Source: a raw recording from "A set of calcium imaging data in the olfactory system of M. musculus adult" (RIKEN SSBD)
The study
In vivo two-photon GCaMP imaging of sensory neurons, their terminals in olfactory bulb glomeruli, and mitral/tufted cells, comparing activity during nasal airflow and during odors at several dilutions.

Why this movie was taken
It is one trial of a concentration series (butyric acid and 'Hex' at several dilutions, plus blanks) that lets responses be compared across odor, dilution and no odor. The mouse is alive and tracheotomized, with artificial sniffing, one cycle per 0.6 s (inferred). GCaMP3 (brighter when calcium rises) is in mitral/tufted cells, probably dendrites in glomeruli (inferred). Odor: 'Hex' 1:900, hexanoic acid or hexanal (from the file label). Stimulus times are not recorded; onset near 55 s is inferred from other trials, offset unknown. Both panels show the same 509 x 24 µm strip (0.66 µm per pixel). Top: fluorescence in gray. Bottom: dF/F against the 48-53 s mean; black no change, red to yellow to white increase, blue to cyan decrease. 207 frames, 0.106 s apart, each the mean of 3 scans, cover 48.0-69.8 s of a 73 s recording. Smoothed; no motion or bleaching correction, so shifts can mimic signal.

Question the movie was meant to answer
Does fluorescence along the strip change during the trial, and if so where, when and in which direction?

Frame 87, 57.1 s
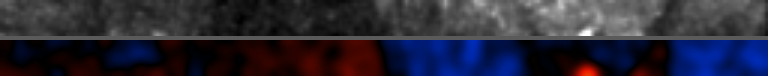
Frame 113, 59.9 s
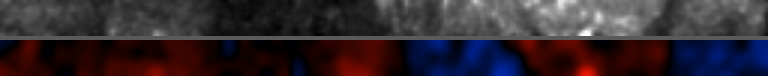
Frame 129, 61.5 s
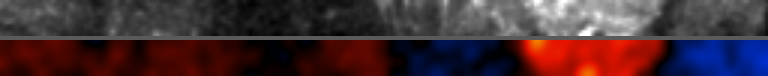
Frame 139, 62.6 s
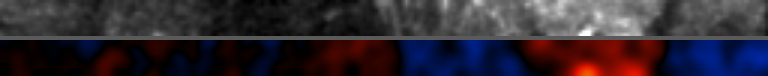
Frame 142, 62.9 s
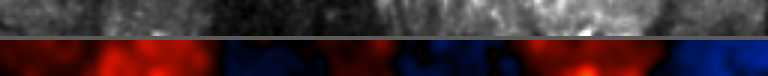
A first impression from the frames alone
A glomerulus loses both its mean calcium and its sniff beat from the first cycle after inferred odor onset. Seen: the patch keeps a full beat until about 55 s, misses its rise near 55.3 s, and lies low and nearly flat from about 56 s to 63.6 s, while the dim patch keeps its normal beat. The notes record no such loss in the blank trial and the same loss at 1:8100. Established: some sensory neurons respond to airflow as well as odor. Inference: 'Hex' may remove this glomerulus's airflow drive, through receptor-level suppression, presynaptic inhibition of the axons, or inhibition of the tufts. Loss of modulation is more telling than a fall in mean. A plateau at the old trough level would suggest that only phasic drive was lost; a plateau below it would suggest that tonic activity was suppressed too.

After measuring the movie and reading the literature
Odor suppresses one glomerulus's normal sniff-by-sniff pulse
When an odor arrives, one cluster of nerve-cell branches in the mouse smell centre dims and nearly loses its usual pulse with each artificial sniff for about eight seconds, while some other patches in the same strip keep pulsing; a second odor does the same about two seconds later.

What cannot be tested comes first: there is no sensory-terminal or glutamate signal, no airflow or stimulus record, no inert label and no repeat of a condition. Cause and site are inferred.

What is seen: a mitral/tufted glomerulus at the end of the strip pulses with each artificial sniff, about 130 degrees out of phase with patch 2. In Hex 1:900 its last normal peak is at 54.7-54.8 s. The next rise never comes; fluorescence falls to about 80%, stays low and nearly flat until about 63 s, then mean and beat return. The beat drops from 9.6% to 2.3%. Across the series the native-phase beat is lost in 4 of 4 odor trials and 0 of 1 blank, in one mouse; blank windows never fall below 0.77 of earlier size in any patch tested.

The data's processing is unlikely to cause this. Averaging three scans gives 0.106 s samples against a 0.6 s cycle, and the same averaging and smoothing leave the beat intact in patches 1 and 2; omitting gamma correction changes nothing. The dF/F colors were not used. Lateral shift is at most 0.2 pixel under Hex. Axial motion was not measurable.

Measurements against a simple reading: Hex 1:8100 keeps about half its amplitude at nearly opposite phase, regrowing late in the odor. This may be stray signal from neighbors or a real phase shift. The effect is not special to Hex, since butyric acid does it about two seconds later, nor to this patch, since patch 4 loses about half its beat under Hex and patch 1 loses more than half under butyric acid 1:100. Patch 4's mean was already drifting down before odor at 1:900.

The first reader's plateau test is not decisive. Indicator decay keeps troughs above baseline, so phasic loss alone predicts a plateau below trough. With decay times from the same traces the prediction matches, but that is partly circular; times from other decays predict 0.03-0.05, less than the 0.066-0.078 seen at 1:900, suggesting some tonic loss there.

Best explanation: ordinary odor-evoked suppression of an airflow-driven glomerulus. Reduced excitatory drive is slightly favored, because suppressed calcium usually accompanies suppressed glutamate in awake mice (PMC8059884) and Hex acts at once. Inhibition within the bulb remains possible; patch 5 as its source is not supported.

The nearest paper opened is PMC8059884. Suppressed glomeruli and airflow drive are both established. What is left is the cycle-by-cycle detail and the odor-specific delay in one glomerulus. The likely source paper, which probably plots these traces, could not be read.

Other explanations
1. Postsynaptic or lateral inhibition (about 0.40, can coexist). For: butyric acid suppression follows strong activity elsewhere. Against: no large excited patch at Hex onset, though a small zone near x 330-390 is excited at 1:900. Patch 5 as the source is not supported: cycle-mean correlation -0.19 and -0.06 under Hex, although its burst coincides with P6's lowest cycles. Glomeruli outside the strip are unseen.
2. Phase shift of a weaker beat rather than loss (about 0.25 for Hex 1:8100, less elsewhere). For: signed beat -0.52 there, regrowing late. Against: the residue has the phase of neighbors, so stray light or motion could supply it. Not separable here.
3. Receptor-level inhibition specific to Hex as sole cause (about 0.15): immediate at both dilutions, but butyric acid ends the same way; different causes per odor remain possible.
4. Adaptation or depolarization block: fits butyric acid 1:100 (excited, then silent), not Hex.
5. Axial motion or focus (about 0.04): no axial measure exists. Lateral shift is small, texture recovers, neighbors rise or keep beating, blank lacks it. Texture contrast falls 26% at 1:900, as either dimming or defocus could give.
6. Blood volume (about 0.02): a 17% mean fall cannot cut the beat to a quarter within a cycle; no inert label to exclude it directly.
7. Sniffing failure: excluded under Hex, since patches 1 and 2 beat on. Bleaching: excluded by recovery.

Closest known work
Nearest opened: PMC8059884 (passages): glutamate and calcium imaged in the same M/T glomeruli; odor suppression, usually with reduced glutamate in awake mice, attributed to OSN adaptation, receptor-level inhibition or loss of external tufted drive. Same: suppressed M/T calcium. Differs: no per-cycle airflow-beat loss found in the passages read.
PMC6597857 (passages): artificial inhalation, M/T imaging; cites about a third of M/T cells showing odor suppression of ongoing activity, and more suppression at 2 Hz (Economo 2016). Differs: 0.25 Hz inhalation, inhalation averages.
PMC11908152 (passages): suppressed M/T glomeruli across concentrations, awake mice.
PMC7335155 (passages): antagonism and inhibitory responses in sensory neurons, not M/T.
PMC13116878 (passages): airflow-driven basal glomerular activity; cites Iwata 2017.
PMC3610170 (opened; no passage matched). PMC7378796 (abstract opening only). Economo 2016, PMC6474342: not in the collection, probably closest, not read.
LEFT AS NEW, among what I could read: only the per-cycle detail and odor-specific delay in one glomerulus.

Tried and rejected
Lateral motion: rejected for the Hex trials; Bua 1:100 drifts about 0.9 px after 65 s, so its late values are not used. Hex specificity: rejected (2 of 2 butyric acid trials). P6 specificity: rejected (patch 4 under Hex; patch 1 in Bua 1:100, mean 0.995 v. 0.994). Patch 5 as inhibitor: not supported, and Bua 1:8100 excites patch 5 from 55.3 s but P6 falls only from 57 s. Gamma correction as cause: rejected. 'Native beat survives at reduced size': rejected for Hex by sign. 'Beat fully abolished': dropped for Hex 1:8100. 'Phasic-only loss': my first model agreement relied on tau from the same traces; tau from other decays predicts a smaller gap than seen at 1:900, so it is no longer favored. One offset-decay fit (Bua 1:100 patch 4, tau 1.87±1.77 s) failed and was not used.

